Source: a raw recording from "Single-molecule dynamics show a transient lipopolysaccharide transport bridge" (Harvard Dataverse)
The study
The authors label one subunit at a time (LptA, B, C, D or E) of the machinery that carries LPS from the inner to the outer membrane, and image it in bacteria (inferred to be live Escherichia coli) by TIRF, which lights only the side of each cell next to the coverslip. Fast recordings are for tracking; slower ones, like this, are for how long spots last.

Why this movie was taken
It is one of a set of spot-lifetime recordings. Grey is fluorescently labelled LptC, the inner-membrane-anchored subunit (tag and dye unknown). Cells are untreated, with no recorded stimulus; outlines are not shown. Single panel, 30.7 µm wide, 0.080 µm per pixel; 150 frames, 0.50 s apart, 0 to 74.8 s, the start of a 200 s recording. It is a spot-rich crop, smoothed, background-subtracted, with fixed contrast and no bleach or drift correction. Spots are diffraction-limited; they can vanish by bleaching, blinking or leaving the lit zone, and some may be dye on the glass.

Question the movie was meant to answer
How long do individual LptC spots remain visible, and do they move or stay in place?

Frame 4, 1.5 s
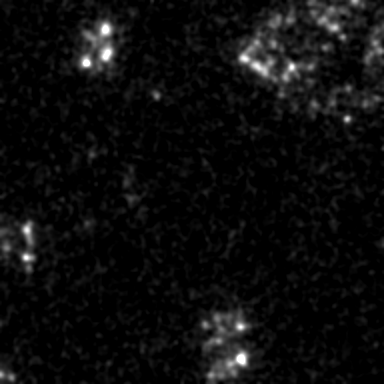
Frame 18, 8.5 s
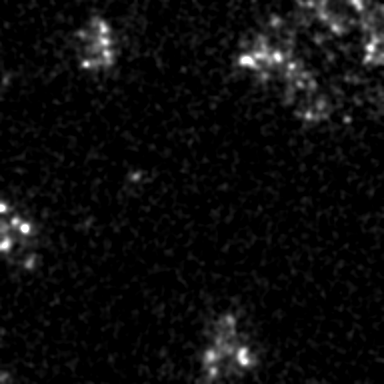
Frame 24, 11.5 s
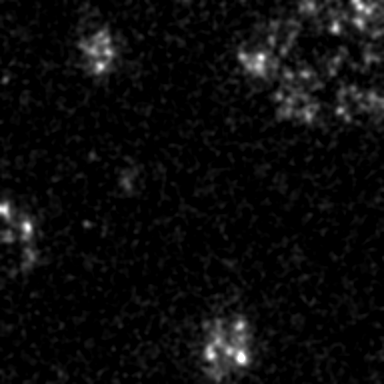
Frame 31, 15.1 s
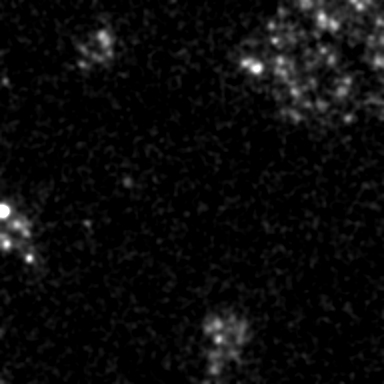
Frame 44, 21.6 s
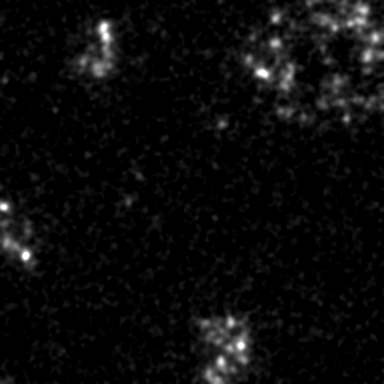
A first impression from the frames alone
One stretch of membrane repeatedly gains and loses bright LptC signal all movie long. Seen: a peak returns to nearly the same place, within a few tenths of a micrometre by eye, at 1.5, 2.0, 4.0, 8.5, 11.5, 31.6, 34.1, 53.2, 55.2, 61.7, 65.3, 68.3, 70.3 and 74.8 s. Its brightness swings from among the strongest in the field to near haze (28.6, 65.8 s). The notes left 'dye beneath a cell' open for the most constant site here. A single fixed dye should be on or off at one level, so swings over many levels argue against that. Inference: several LptC copies repeatedly gather and leave, as expected if a lasting outer-membrane LptD/E cluster acts as a docking hub while LptC turns over. Blinking of several fixed dyes is the main rival.

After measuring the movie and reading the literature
Bright "site" is one whole flickering cell
The place that seems to gain and lose LptC again and again is one short bacterium about 2 micrometres long, and its bright spots turn up all along it, as a few moving molecules would give without any docking point.

The tests that would settle a docking hub, fixed cells and LptD in a second colour, cannot be run here. What follows rests on one cell in one movie, compared with 27 cells in the same movie and 32 in four others.

LptC sits in the inner membrane and joins the bridge carrying LPS outward. The first reader saw one stretch of membrane repeatedly brighten and fade, and suggested LptC docking at a lasting LptD/E hub.

The brightening is real; the single place is not. The 'stretch' is one whole cell about 1.9 µm long in a patch of about eight. Its signal varies over many levels, but in the 14 listed frames the brightest peak spans 1.52 µm; 7 of 14 lie within 0.3 µm of their median. It jumps a median 0.29 µm between frames. A truly fixed spot in the same patch is found in 97% of frames with 0.05-0.06 µm scatter; the reported cell's best point reaches 35%.

Nor is the cell unusual. Its peak-to-mean occupancy, 1.54, is below the lower quartile (1.79) of the 27 segmented cells. In the other movies, one LptB, no point dominates in 30 of 32 cells, although bleaching and thresholds differ.

A hub-free simulation with 4-6 mobile copies and some haze reproduces the cell's fluctuation size and decay, and 4 of 16 runs are at least as concentrated. It was tuned, and still gives too many peaks per frame; earlier versions fitted worse.

Several results go against this reading. Peaks near y 353 and 362 exceed a flat shuffle, though that ignores cell ends and peak exclusion. Planted-hub tests show that an extra 30% of frames would be noticed, but 20% at y 355 or 10% at y 362 could hide. Fixed spots also vary in brightness (CV 0.24-0.33), so many levels alone do not rule out fixed dyes; the spread of positions does most of that work.

Lamp or focus changes are unlikely because patches change independently from frame to frame. Excerpting could have produced the impression: a bright peak is present somewhere in this cell in 99 of 150 frames, and saturation, smoothing and still frames make separate spots look like one returning blob.

Best explanation (inferred, about 0.85): a few mobile LptC copies overlapping by chance. The source paper could not be opened. LptD islands are known (PMC11912417), but nothing here links LptC to them. The finding is ordinary.

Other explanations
1. Lasting LptD/E hub (about 0.07). For: two axial preferences beat a flat shuffle. Against: 1.52 µm spread; ratio lower than most cells; within hub-free runs (maxima 1.72-1.73). Moving a peak to one point in 30% of frames would give 1.81 (y 355) or 2.03 (y 362), which would stand out; at y 355, 20% (1.61) would hide, and at y 362, 10% (1.70) would hide. No LptD channel.

2. Several fixed blinking dyes (about 0.04). For: even the fixed spots vary in brightness (CV 0.24-0.33), so the first reader's argument that many levels exclude fixed dye is weak. Against: positions fill the cell, whereas the fixed spot stays within 0.06 µm. No fixed-cell control.

3. Focus, illumination or drift (about 0.02). For: about 2 px drift; brightness levels of patches correlate weakly (up to 0.34). Against: frame-to-frame changes do not correlate; drift is much smaller than the 19 px spread.

4. Excerpting (contributes to the main explanation): a peak above DoG 60 occurs somewhere in this cell in 99 of 150 frames, so 14 bright stills are easily found.

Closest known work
Nearest opened: PMC11912417 (passages). Same organism and pathway; LptD seen by 3D-SIM as islands randomly distributed in the outer membrane. It makes hubs conceivable; the passages read do not show LptC returning to them. Nothing is left as new from this movie.

PMC5147803 (passages opened): inner-membrane TonB and FepA tracked in live E. coli, both confined, with simulation of curvature and exposure blur. Different proteins.

PMC10842706 (source; not opened, unavailable).

PMC13742822 (opened, abstract only): LptB2FGC-LptH structures; no cell imaging.

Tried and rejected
First simulation: the observed window included neighbouring cells, so its recurrence values were dropped.
Second simulation: cell-only, but decay and peak density fitted poorly; supplemented by the closer fit in a check.
Uniform axial shuffle: significant, but it ignores cell ends and peak exclusion.
Episode counts in other movies: not used as repeats, because dim fixed spots near threshold can also make many episodes; replaced by per-cell statistics.
Copy-number levels: not attempted, as the data are smoothed, 8-bit and saturated.

